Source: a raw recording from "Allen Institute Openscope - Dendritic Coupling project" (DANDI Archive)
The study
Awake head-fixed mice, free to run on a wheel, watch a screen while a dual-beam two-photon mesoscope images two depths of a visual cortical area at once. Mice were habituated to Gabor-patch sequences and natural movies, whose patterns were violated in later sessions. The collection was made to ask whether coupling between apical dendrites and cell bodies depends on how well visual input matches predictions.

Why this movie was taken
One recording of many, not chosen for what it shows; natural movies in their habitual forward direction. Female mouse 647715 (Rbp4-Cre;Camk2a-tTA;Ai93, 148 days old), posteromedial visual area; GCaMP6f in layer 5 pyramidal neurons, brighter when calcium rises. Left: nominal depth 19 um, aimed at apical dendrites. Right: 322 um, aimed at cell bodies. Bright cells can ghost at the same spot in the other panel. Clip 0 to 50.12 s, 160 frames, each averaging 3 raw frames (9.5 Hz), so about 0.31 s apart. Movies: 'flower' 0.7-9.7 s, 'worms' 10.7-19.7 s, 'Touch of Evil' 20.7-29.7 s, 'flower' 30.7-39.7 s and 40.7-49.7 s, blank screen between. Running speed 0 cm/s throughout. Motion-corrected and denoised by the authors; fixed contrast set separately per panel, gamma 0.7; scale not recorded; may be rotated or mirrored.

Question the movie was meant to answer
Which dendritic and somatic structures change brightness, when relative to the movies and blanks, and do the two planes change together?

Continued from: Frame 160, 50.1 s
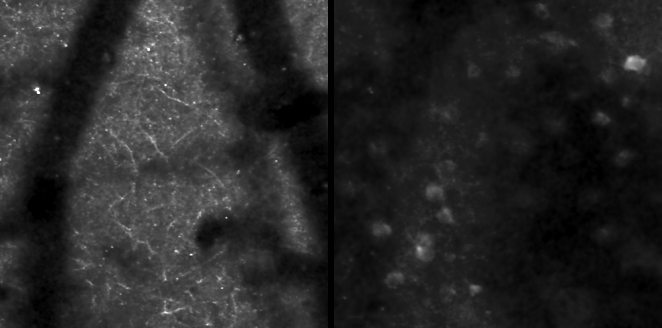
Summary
Layer 5 pyramidal neurons probably combine input near the soma with input to layer 1 tufts, and spikes or dendritic calcium spikes can link the two. In this still mouse, brief, sparse calcium transients passed from cell to cell, while the surrounding layer 1 neuropil stayed comparatively steady. Two somata fired just after the first 'flower' (10.1 s). Layer 1 dendrites then activated in successive groups during 'worms' (13.2, 14.8, 15.8 and 16.7-17.0 s). One soma saturated at 18.0 s and burst again at 33.1 and 47.9 s. Its lower neighbour, one of the 10.1 s pair, burst again at 20.2, 21.4 and about 26 s. The brightest-at-rest neuron burst at 22.7 and 42.6 s, and a ring-shaped soma at 29.9 s. The repeated 'flower' was mostly quiet. In the third showing, adjoining dendrites peaked separately (46.0 and 47.0 s). By 50.1 s both planes were near rest. The fast rises and slower decays fit short spike bursts reported by GCaMP6f.

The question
The movie answers this partly. It clearly shows which structures change: individual somata, some proximal dendrites and discrete layer 1 processes, during both movies and blanks. Somata fired around the first four movie endings (10.1, 20.2, 29.9 and 40.3 s) but not the last, and mostly different cells took part, so offset drive is unproven. Most cells did not repeat across the three 'flower' showings. The exception is an edge cell, which rose 4.3, 4.3 and 4.7-5.0 s into them, and apparently again at this phase three days later, so it is probably stimulus-locked. The planes often change together, and several pairings repeat: a blurred soma with the same dendrites at 6.3-6.6 and 14.8 s, another at 13.2 and 24.0 s, the thick-process cell at 23.6, 25.2 and 42.9 s, and the brightest-at-rest cell at 22.7 and 42.6 s. They also separate: somata at 19.2, 31.8 and 43.8 s had no layer 1 partner. In other work in V1, tuft events almost always accompany somatic ones, while about 40% of somatic events fade before the tuft [PMC6974354]. Untraced trunks, crosstalk (clear for the brightest cell) and unsampled cells prevent a measurement of coupling within a neuron.

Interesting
1. An apparent fork lit one daughter at 13.2 s and the other at 16.7-17.0 s, with slightly offset stems, and a V's limbs peaked about a second apart at 46-47 s. Overlapping tufts of different cells are more likely than branch-specific spikes, because only about 3% of tuft transients in V1 were branch-specific [PMC6974354]. Sparse labelling with a traced z-stack would test it.

2. One neuron's four bursts (10.1, 20.2, 21.4 and about 26 s) were each joined by the same small beaded segment. The larger group near the top and lower edge at 20.2 s did not follow it; its top branch returned at 39.1 s with a different soma. Repeated events can therefore separate true partners from chance overlap (moderate confidence). Longer recordings with traced trunks would test it.

3. The brightest-at-rest neuron burst strongly twice, each time with the same thin processes near the top. High indicator level probably explains its baseline (moderate confidence), and the processes may be its tuft; the structure at its matching position is probably crosstalk. Cell-attached recording, single-cell filling and crosstalk controls would test this.

